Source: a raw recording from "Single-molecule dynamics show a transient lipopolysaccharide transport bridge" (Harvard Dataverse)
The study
The authors label one subunit of the machine at a time (LptA, B, C, D or E) and film single molecules by TIRF microscopy, which lights only the side of each cell next to the coverslip. The bacteria are inferred to be live Escherichia coli. By general knowledge, these proteins carry LPS from the inner to the outer membrane.

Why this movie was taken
It is one of several recordings for measuring spot lifetimes, here in untreated cells with no stimulus during the movie. Grey is fluorescently labelled LptA, the periplasmic subunit; tag and dye are unknown. Cell outlines are not shown. The 150 frames, 0.50 s apart (0 to 74.8 s), are the start of a 400-frame, 200 s recording. The view is a spot-rich 30.7 µm square cropped from an 82 µm field, 0.080 µm per pixel, lightly smoothed, with a static background subtracted and fixed contrast; the brightest spots saturate. There is no bleach or drift correction. Spots are diffraction-limited and can also vanish by bleaching, blinking or leaving the lit zone; some may be dye on the glass. Brightness and spot counts cannot be compared between movies.

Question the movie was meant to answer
How long do individual labelled LptA spots stay visible in untreated cells?

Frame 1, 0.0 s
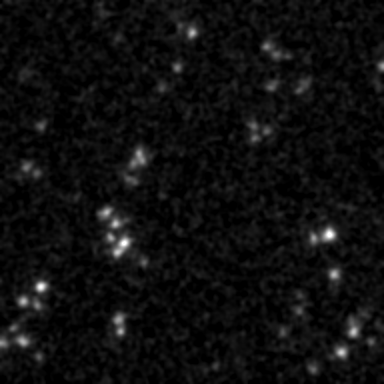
LptA is the periplasmic link in the machine that moves lipopolysaccharide to the cell surface. In other work, the ATPase LptB, with LptF and LptG, extracts LPS from the inner membrane and passes it through LptC to LptA. LptA's jellyroll folds join end to end into a bridge that docks on LptD, which, with LptE, inserts LPS into the outer leaflet. Successive LPS molecules are thought to be pushed along this bridge by ATP hydrolysis at the inner membrane. LptA has no membrane anchor, so a copy outside a bridge should diffuse through the periplasm and blur, whereas one held between the two membranes should form a compact spot. Spot lifetime therefore probes how long LptA stays in a bridge, although bleaching, blinking and departure from the lit zone also shorten it.

At the start, labelled LptA is already concentrated at a few dozen discrete sites, many in groups of two to five spread over 1 to 4 µm. That spacing fits several sites on one bacterium, but without outlines the assignment is a guess. The brightest spots may hold more than one labelled LptA or lie closer to the glass. Compact spots are consistent with bridge-bound LptA, but one frame cannot show binding or its duration.

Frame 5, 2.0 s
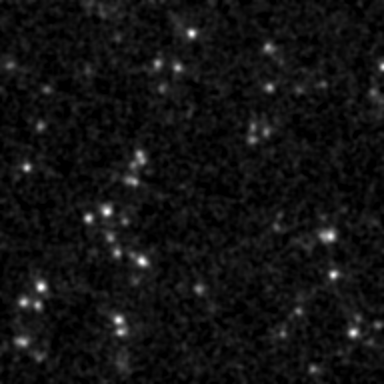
Many LptA molecules are held firmly while others come and go within a second or two. The compact group of three and the nearby pair keep essentially the same positions through all five frames. Periplasmic proteins in other bacteria diffuse at tenths of a µm²/s or faster [PMC3813593], so a free copy should wander roughly a micrometre or more in this time. These copies are therefore tethered, consistent with bridges spanning the envelope, although dye on the glass would also stay still.

Turnover is clearest in the crowded cluster nearby. One of its brightest spots dims by 0.5 s, as a weak spot appears partway toward a faint neighbour about 2 µm away. By 1.0 s the bright spot is gone and the neighbour is bright, and it persists, so a copy may have moved from one site to the other. At the opposite end, a diffuse patch at 1.0 to 1.5 s gives way to a compact spot at 2.0 s, possibly mobile LptA being captured. Bleaching could explain the loss but not the gains, which fit LptA joining sites or dyes recovering from blinking.

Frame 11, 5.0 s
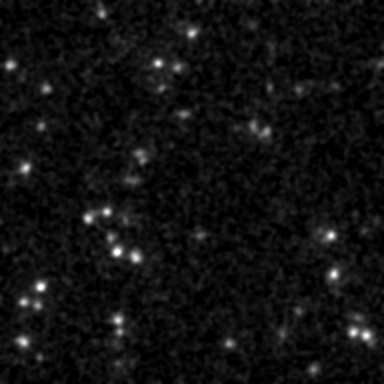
LptA appears to switch between held and mobile states within one cell envelope. In the crowded cluster, the bright spot at one end holds through 3.0 s, broadens and dims at 3.5 s, and is only a faint smear at 4.0 to 4.5 s. A compact spot then forms at 5.0 s, about 0.6 µm from the original site. The sequence fits LptA leaving one bridge, diffusing in the periplasm and being caught at another, though bleaching plus the arrival of a different copy would look similar. A site about 2 µm away brightens at 4.0 s and stays bright, probably through another arrival or dye recovery, since the smear is still present then.

New spots also appear by 4.5 s beside the bright lower-right spot and at a previously empty site, while an isolated one is lost by 4.0 s. The compact trio has now held for 5 s, so LptA dwell times seem to vary widely, unless those are dye on the glass.

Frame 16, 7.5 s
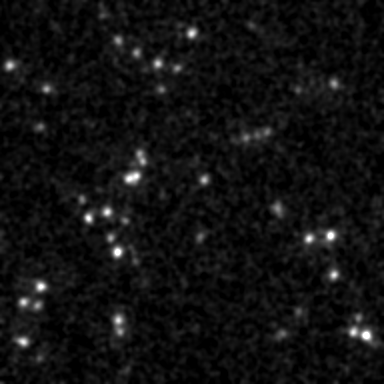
LptA keeps exchanging between held and mobile states, and single binding episodes can now be followed from start to near finish. At one edge of the crowded cluster, a diffuse patch at 6.0 s tightens into a compact spot by 6.5 s, holds at 7.0 s and fades at 7.5 s, as if a bridge caught a copy for about a second. Across the cluster, a bright copy held through 6.5 s dims at 7.0 s and leaves a faint streak at 7.5 s, which fits release better than bleaching.

Just above the cluster, a smear condenses into two bright, touching spots by 7.0 to 7.5 s, probably two captures at nearby sites. Elsewhere, one member of a pair leaves its site by 6.5 s, is compact about 1.1 µm away at 7.0 s and spreads into a weak band nearly 3 µm long by 7.5 s, suggesting LptA moving along one cell while its partner stays held at the end of that band. Three isolated spots vanish within 0.5 s of 5.0 s, where bleaching and release cannot be separated. The compact trio still holds, so its lifetimes exceed 7 s or it is dye on the glass.

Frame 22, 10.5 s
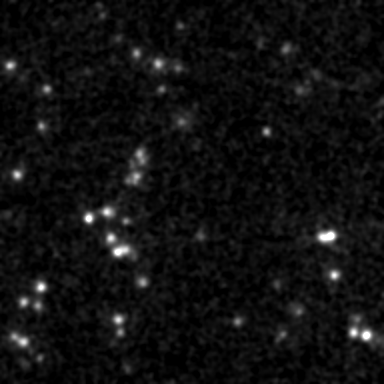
LptA release is clearer than capture in this interval. The copy spread along a 3 µm band at 7.5 s is no longer visible by 8.0 s, leaving only the partner spot at one end. That site was already occupied and becomes only about a fifth brighter, so capture there is weakly supported and the mobile copy may instead have bleached or left the lit zone. Toward the upper right, a spot at 7.5 s smears into a similar band by 8.0 s and then scatters. A bleached dye would simply go dark, so this favours release.

In the right-hand pair, one member holds while the other leaves its site, appears beside its partner at 8.5 s, streaks away at 9.0 s and returns close by at 10.0 to 10.5 s. Repeated brief captures in one envelope would explain this. In the crowded cluster, the streak noted at 7.5 s keeps shifting until 9.0 s, strengthening the case for release there. Another spot dims at 8.0 s and recovers in place, probably blinking, which could split one dwell into two. The trio still holds.

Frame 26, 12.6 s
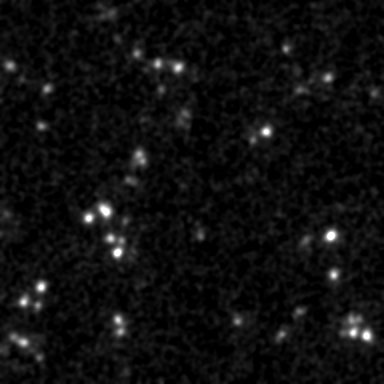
LptA copies continue to leave held sites and settle at others nearby. In the crowded cluster, the neighbour of the brightest lower spot stays compact through 11.5 s, spreads into a faint arc at 12.0 s, and is followed by a weak compact spot about 0.9 µm away at 12.6 s. Release followed by recapture explains this best, although the new spot may be a different copy. At the cluster's other end, faint haze around the upper pair at 11.5 s precedes a second spot touching one member at 12.6 s, probably a capture.

The mobile partner in the right-hand pair leaves by 12.0 s, and a streak about 2 µm away at 12.6 s may be that copy. Where LptA scattered earlier toward the upper right, a compact spot forms from 11.0 s and strengthens, consistent with rebinding. A left-edge spot vanishes, returns weakly in place at 11.5 s and is lost by 12.0 s, where blinking and brief rebinding cannot be separated. The trio persists beyond 12 s.

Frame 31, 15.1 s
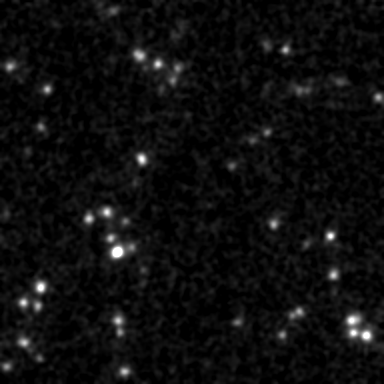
LptA copies mingle and separate at closely spaced sites, and some bright spots seem to hold more than one labelled copy. Just above the crowded cluster, a lobed patch tightens into one bright spot at 13.6 s, splits into lobes at 14.1 s, blurs at 14.6 s and is compact again at 15.1 s. This fits two or more copies making brief, repeated captures. The two captures inferred at 7.5 s were about 1.6 µm away and had already ended by 11 s, so they lasted about 3 s. The cluster's brightest site gains signal at 14.1 s, as if another copy joined it.

Elsewhere, a bright spot dims between 12.6 and 13.6 s but keeps a weaker signal in place, as if one of several copies bleached or left. In the upper row of three, the right member weakens as a second spot appears 1.1 µm away at 14.1 s, which favours transfer over bleaching.

Toward the upper right, a spot compact through 14.1 s spreads into a streak by 15.1 s, probably release. The capture beside the cluster's upper pair lasts only about 1 s. The trio still holds at 15 s.

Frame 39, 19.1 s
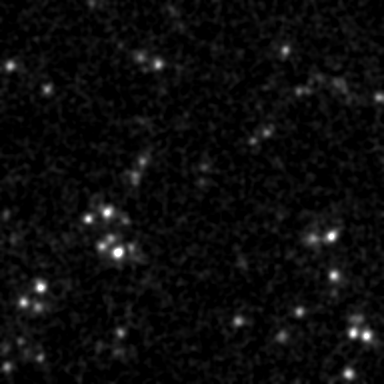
LptA keeps moving between nearby sites, with captures lasting from under a second to several seconds. An isolated copy toward the left edge broadens at 17.1 s, is compact about 1 µm away at 17.6 s and is gone by 18.6 s, fitting release, brief recapture and loss. In the crowded cluster, a spot appears at 17.1 s about 1.4 µm from the brightest one and holds through 19.1 s, probably a capture. The brightest spot weakened by about a fifth between 16.1 and 17.1 s, so one of several copies there may have moved across. Just above, the bright patch, compact again at 16.6 s, fades and becomes two weak spots by 18.6 s, supporting multiple copies.

Below the trio, a copy held through 16.6 s collapses to haze at 17.1 s, favouring release. The upper member of a nearby pair vanishes at the same time without clear haze, so bleaching is equally possible. All three members of the trio stay in place with no lasting change in signal, so dwells there now exceed 19 s, with dye on the glass still not excluded.

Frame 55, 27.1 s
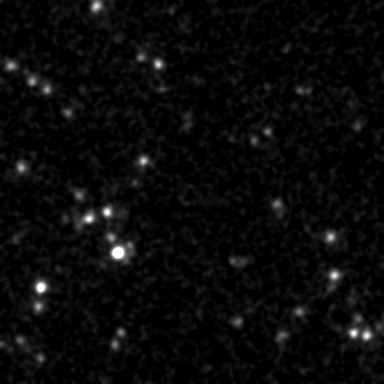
LptA is still being caught at new sites while one of its longest-held copies is finally lost. The trio's left member stays compact through 26.1 s and is gone by 26.6 s without nearby haze, so bleaching or release within one frame interval are both possible. Because it was there at the start, its dwell exceeds 26 s. The upper member stays put, weakens by about a fifth near 22 s and recovers by 23 s to slightly above its earlier level, perhaps as copies exchange or a dye recovers.

At the left edge, a diffuse patch at 23.1 s becomes compact by 27.1 s, fitting gradual capture. Sites gained at 23.1 and 24.1 s turn two upper-left spots into a row of four spanning 6 µm, probably more than one cell. In the crowded cluster, the brightest site is two-lobed at 24.1 s and brighter by 25.6 s, suggesting another copy settles within the resolution limit. A nearby capture held from 22.6 to 26.1 s ends in faint haze, probably release. The bright lower-right spot, present since 17.1 s, vanishes after 24.6 s with no smear, consistent with bleaching.

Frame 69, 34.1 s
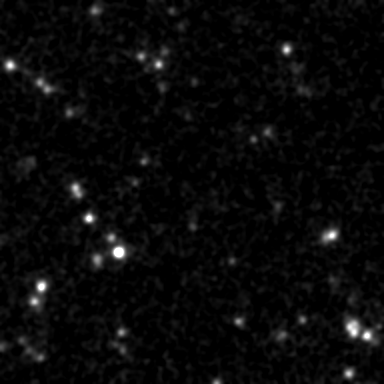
LptA keeps leaving and refilling sites in the crowded cluster, probably by release and recapture within the envelope. The right member of its upper pair, held since the start, is compact through 28.6 s and lost by 29.6 s. A weaker spot is back close to that place at 31.1 s, drifts about 0.4 µm by 32.6 s and is gone by 34.1 s. That drift favours brief rebinding over blinking. Nearby, a weak spot becomes brighter and two-lobed from 31.6 s, fitting a second copy settling alongside. A spot about 1.8 µm from the brightest one appears at 30.6 s, is absent at 31.6 s and returns by 33.1 s. Its position varies by up to about 0.5 µm, so a copy may be pausing in one region rather than reusing one exact site.

The left-edge capture ends by 29.6 s, leaving haze later, which favours release. On the right, one spot held since the start is lost by 30.6 s as another 3 µm away brightens, then elongates; transfer plus a further arrival could explain this. The trio's upper member still holds, beyond 34 s, while the lower, steady until 33.1 s, brightens and shifts about 0.5 µm by 34.1 s. That shift argues against glass-fixed dye there, unless a different copy arrived.

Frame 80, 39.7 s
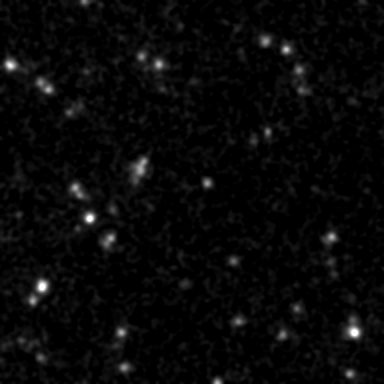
The crowded cluster loses its brightest LptA site, while other sites fill. That spot dims by about a third at 35.6 to 36.6 s and recovers by 37.1 s, as if one copy left and another joined. It then holds through 39.2 s and is gone by 39.7 s without haze, after at least 39 s in place, whereas its two-lobed neighbour stays. If several copies shared the site, separate bleaching should usually leave a dimmer remnant, so joint release deserves weight, although saturation may have hidden a smaller last step. Its partner about 1.7 µm away shifts and weakens at 35.1 s and is empty by 36.1 s, favouring release.

At the lower right, the brighter member of a close pair, steady since 4.5 s, is lost by 34.6 s after about 30 s. Just above the cluster, a weak spot gains haze and brightens into a lobed patch about 2 µm long by 39.7 s, probably several copies confined in one envelope. Further right, a copy wanders about a micrometre between 35.1 and 37.1 s and then settles, as expected of capture. Two sites strengthen at the upper right from 38.7 s, through arrival or dye recovery. The trio's upper member still holds, close to 40 s, so long dwells coexist with brief ones.

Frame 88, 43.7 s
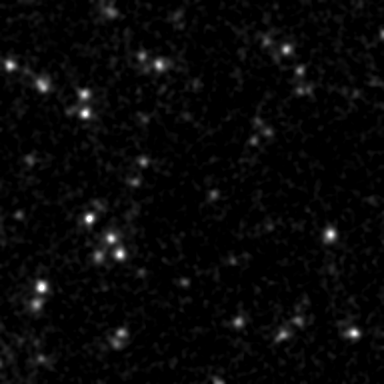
LptA in the crowded cluster spreads and settles again, supporting several labelled copies in that envelope. The compact lobed signal at its lower end broadens by 41.2 s and weakens to one spot plus haze at 41.7 s. A second compact spot forms about 1.5 µm away at 42.2 s, is gone at 42.7 s, returns as haze at 43.2 s and is compact again at 43.7 s, as a third site fills. Repeated captures of half a second or less explain this best. A bright copy nearby never moves, whereas the cluster's upper pair fades from 42.2 s and is gone by 43.2 s, through release or bleaching.

Just above, the lobed patch loses signal and ends as two weak spots, so its mobile copies were not durably held. The copy thought to have settled further right vanishes by 41.2 s; a weaker spot 1 µm away from 42.2 s may be it, recaptured.

Toward the upper left, an empty site fills by 41.2 s and holds. A neighbour 1.5 µm away goes from haze at 43.2 s to a compact spot at 43.7 s, as expected of capture.

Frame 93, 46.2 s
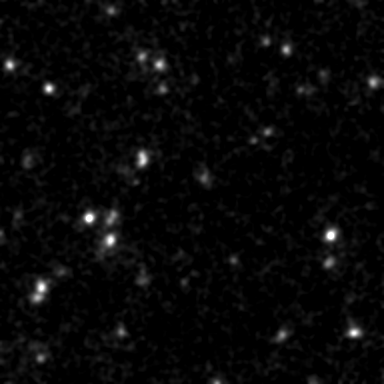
LptA empties two docking sites in the crowded cluster together, while mobile copies in the same patch are caught elsewhere. Its two lower spots, one bright, vanish between 43.7 and 44.2 s. Haze at the opposite end becomes an arc about 2 µm long at 44.7 s and condenses into a weak two-lobed spot by 46.2 s. Release followed by recapture could explain this, but faint haze was already there before the loss. The bright neighbour stays fixed, so the cell itself is not moving.

Just above, two weak spots 1.8 µm apart are joined by a streak at 45.7 s. By 46.2 s the upper one is brighter and elongated while the lower is still faintly visible, as expected if a mobile copy is caught beside a held one.

Toward the left edge, two copies held about 0.7 µm apart give way to one spot that ends near the lower site, about as bright as the two together. The copies may have come together, but overlap of their images makes its 0.6 µm shift a poor measure of one molecule's speed. A nearby bright pair disappears one member at a time by 45.7 s, through release or bleaching. Lower in the field, a steady faint spot present since 10.0 s goes dark in one step after 45.2 s, a dwell of about 35 s.

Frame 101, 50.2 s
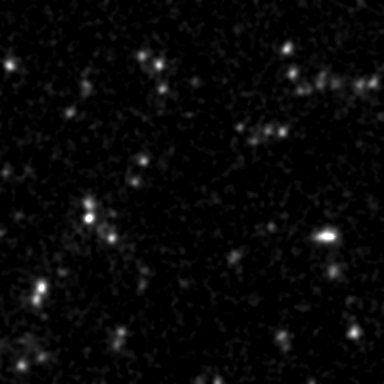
LptA's most recent captures prove short-lived, and mobile copies keep returning to nearby sites. Just above the crowded cluster, the elongated spot blurs by 46.7 s and only the two weak spots 1.8 µm apart are left as clear compact signals by 48.7 s, so that capture lasted a second at most. In the cluster, the weak two-lobed spot disperses by 47.7 s. Beside the bright, unmoving copy, haze at 48.7 s precedes a compact spot 1.1 µm away at 50.2 s, probably a new capture.

Toward the upper left, a bright copy dims abruptly at 46.7 s but leaves a weaker signal in place to 47.2 s, so more than one copy may have shared that site. Haze and weak spots follow, with one compact by 49.2 s about 2.7 µm from the original site; release and recapture would explain this, or bleaching plus another arrival.

In the right-hand pair, the lower copy blurs, settles 0.9 µm away from 48.2 to 49.7 s, then blurs again. Its partner brightens and elongates at 50.2 s, fitting another copy alongside. Low on the left, a close pair loses one member by 46.7 s and regains it nearby by 49.7 s, through rebinding or blinking.

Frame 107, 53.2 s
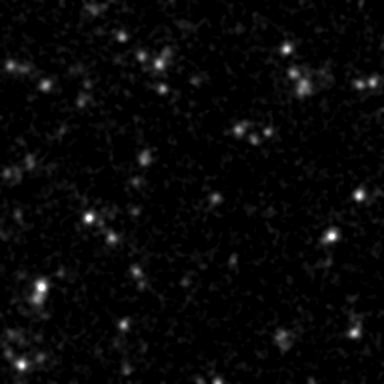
LptA is caught at several new sites while recently occupied ones empty or refill. Toward the upper right, haze about 2 µm long at 50.2 to 51.2 s shrinks as a compact spot strengthens at one end by 51.7 to 52.2 s, then looks two-lobed at 53.2 s, fitting capture and perhaps a second arrival. In the row of four below it, the right member holds through 52.2 s, dims and is gone by 53.2 s as the left end brightens, 3.5 µm away. Periplasmic transfer is possible if they share one cell; otherwise, bleaching plus another arrival.

In the crowded cluster, the capture beside the unmoving copy fades by 51.2 s, reappears slightly shifted at 51.7 s and is lost by 52.7 s. The shift favours rebinding over blinking. Below it, the copy left from the original close pair, held since the start, is lost after 50.7 s. A compact spot about 0.6 µm away strengthens at 51.7 to 52.2 s, so this long dwell may have ended in a move. Low on the left, a pair's lower member smears, empties by 51.7 s and returns weakly from 52.7 s.

On the right, the elongated bright spot becomes compact and its lower neighbour disappears by 51.2 s. A site about 4 µm from the bright spot fills from 51.7 s, too far to assume transfer.

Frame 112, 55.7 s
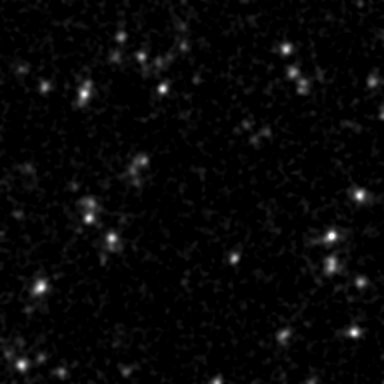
LptA ends two of its longest dwells while other copies are captured nearby. In the upper part of the field, a bright copy held since 2.0 s weakens at 54.2 s and is gone by 54.7 s. Nearer the upper-left corner, another, held since 3.0 s, dims through the interval beside faint haze and is gone by 55.2 s. Each dwell was close to 52 s. Bleaching could end either, although the haze beside the second allows release.

Toward the upper left, two weak spots 1.4 µm apart become an arc at 53.7 s, then a bright lobed spot forms between them at 54.2 s. Its core holds through 55.7 s with short tails, fitting one captured copy with others still nearby.

In the crowded cluster, a new spot appears by 53.7 s, holds for about 1.5 s and is nearly gone at 55.7 s. A broad patch strengthens 1.7 µm away, beside the unmoving copy, probably from release. That patch starts as haze at 54.7 s, so another copy may contribute.

Below the bright right-hand spot, faint haze condenses into a two-lobed signal by 55.7 s, while a nearby site fills by 54.2 s and stays. Right of centre, a row of three fades to haze from 54.2 s, favouring release over bleaching alone. Toward the upper right, the two-lobed site persists, dimmer, consistent with two copies there.

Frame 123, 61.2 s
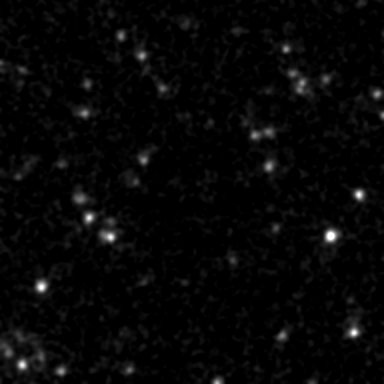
LptA that had dispersed right of centre is caught again, which supports the release inferred there at 54.2 s. The haze thickens at 59.2 s and condenses by 60.2 s into several spots. By 61.2 s two are compact and about 1.1 µm apart, with another held 2.5 µm below, perhaps in a separate cell.

Toward the upper left, the copy captured at 54.2 s holds for about 6 s. A second spot gathers 1.5 µm away from 59.2 s, and by 61.2 s the core is empty. Because that neighbour formed first, simple transfer cannot explain it; release or bleaching of the core remains possible.

Just above the crowded cluster, the patch tightens into a bright two-lobed spot by 58.2 s, then separates by 59.2 s, so capture is again brief. Below the cluster, a compact spot at 56.7 s blurs at 57.2 s and is followed by a bright one 1 µm away from 57.7 to 58.7 s, then nothing at 59.2 s. One copy pausing at two neighbouring sites would explain this, although the overlap at 57.7 s allows two copies. Low on the left, a bright spot at 60.2 s leaves curved haze by 61.2 s, favouring release.

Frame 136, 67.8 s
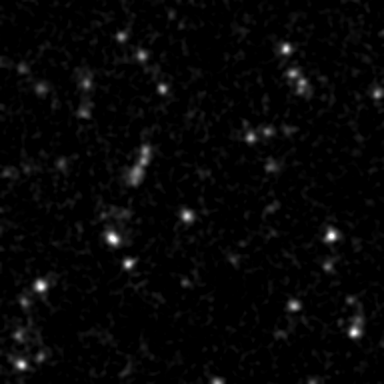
LptA in the crowded cluster ends its longest completed dwell by moving rather than simply going dark. The upper bright copy, in the same place since 2.0 s, is still there at 66.3 s. At 66.8 s the site is empty and a single compact spot of similar brightness lies about 1 µm away, followed by haze at 67.3 to 67.8 s. A dwell of about 64 s therefore probably ended in release, unless one dye bleached just as another copy arrived. A spot that fills below the cluster at 66.8 s is probably a different copy, since the shifted one is still visible.

Just above the cluster, LptA completes a gather-and-release cycle. Two signals draw together at 63.3 s and separate at 64.3 s, and by 65.8 s most of the signal sits in one bright compact spot. It collapses to haze by 66.8 s and spreads into a lobed band about 3 µm long by 67.8 s. The signal survives the spot's loss, so release explains it better than bleaching.

Right of centre, the close pair disperses by 63.3 s and is compact again only at 67.3 s; the copy below holds through 67.3 s, then blurs. Lower right, a faint spot visible since the start goes dark at 63.8 s just as another, 2.3 µm away and twice as bright, appears and holds, so simple transfer of one copy is doubtful. The site filled at 51.7 s, 4 µm from the bright right-hand spot, is lost by 63.3 s without haze, through bleaching or release.

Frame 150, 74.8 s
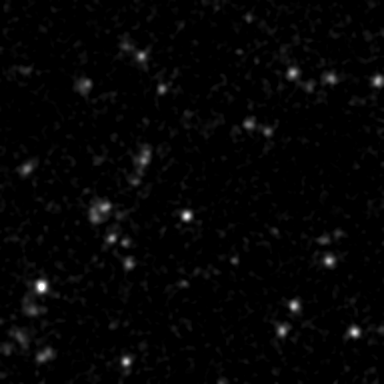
LptA in the crowded cluster keeps alternating between mobile and held states. The haze left there at 67.8 s gives way to a compact spot at 68.8 s, supporting release rather than bleaching. It weakens, disperses by 72.3 s and is compact again at 73.8 s; by 74.8 s a lobed patch lies about 2 µm away, as expected of several confined copies. The bright copy below gains a neighbour 0.8 µm away from 68.3 to 69.3 s, then dims in place by 72.3 s but stays visible, probably because one of several copies bleached or left.

Just above, the band gathers into a bright spot at 68.3 s and then fades, leaving two weak spots nearly 2 µm apart through 73.8 s. The upper spot has been visible all along and the lower in most frames, so mobile copies seem to visit the neighbourhood of lasting sites rather than refill empty ones.

The bright right-hand spot, present since the start, holds through 73.3 s and collapses to haze at 73.8 s; its lower neighbour, about 2 µm away, brightens by 74.8 s, suggesting release and recapture. At the upper right, a bright copy held for about 40 s vanishes after 73.8 s without haze, where bleaching is equally possible. Brief captures and long dwells therefore still coexist.

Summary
LptA links the inner- and outer-membrane parts of the LPS exporter. In other work it forms a bridge from LptC to LptD; a copy outside a bridge should diffuse and blur. The movie fits LptA exchanging between mobile and held states throughout. At 0 s LptA occupies about 40 sites, often grouped over cell-sized distances. Visible spots fall to about half that number by the end, as expected of bleaching, so the decline says nothing certain about binding. Many copies are caught for a second or two, as at the cluster's edge at 6.5 to 7.0 s; others stay for tens of seconds. Release is best supported where a compact spot gives way to a shifted spot or haze and signal later condenses again: right of centre from 54.2 to 61.2 s, above the crowded cluster from 65.8 to 67.8 s, and in the cluster from 66.3 to 68.8 s. Other spots disappear without haze, where bleaching and release cannot be separated. At 74.8 s the trio's upper site is still occupied, while mobile patches persist nearby. Bridges, cell outlines and LPS movement are never seen directly, so bridge binding remains an inference.

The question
The movie answers partly. Visible lifetimes vary widely. Of about 300 spots followed over two or more frames, half last 2 s or less, while 18 last over 30 s; single-frame spots are left out. Dwells with both ends in view include about 6 s for an upper-left copy from 54.2 s, 30 s at the lower right, 35 s for a faint steady spot lost after 45.2 s, 52 s for two upper spots lost near 54 s and 64 s for the cluster's upper copy. The trio's left member lasts over 26 s. Signal at the trio's upper site and at least two others persists for all 74.8 s, though these may hold successive or multiple copies, or dye on glass. Since some spots survive for a minute, bleaching alone is an unlikely cause of most one-second events, although mobile copies, blinking and changes in depth also contribute. Bleaching and departure from the lit zone shorten lifetimes, blinking splits them, unnoticed replacement lengthens them, and spots present at the start or end give only minimum values. Bridge lifetime therefore cannot be read directly.

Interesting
Brief captures seem to happen near lasting sites. Above the crowded cluster, two sites 1.8 µm apart keep weak signals, the upper throughout and the lower in most frames, while brighter mobile signal gathers on or beside them at 13.6, 46.2, 58.2 and 65.8 s. They could be stable bridges where further LptA copies bind for a moment. Confidence is moderate for the pattern, low for its cause; two-colour imaging with LptD or LptC would test it.

Some sites seem to hold several LptA copies, shown by splitting, merging and partial dimming near the cluster at 13.6 to 15.1 s and 68.3 to 72.3 s. This could mean bridges containing several LptA units or neighbouring bridges; how many LptA molecules make one bridge is unknown [PMC8727689]. Confidence is moderate for several copies, low for their arrangement; step-bleaching counts and two-colour LptA would help.

A very long dwell can end by movement. The cluster's upper copy stays put for about 64 s, then a spot of similar brightness appears 1 µm away as the site empties, followed by haze. Long-held LptA may therefore still be exchangeable rather than locked in place. Confidence is moderate, because a bleaching event could coincide with an arrival; faster imaging, and LptA mutants unable to bind LptC, would distinguish these.

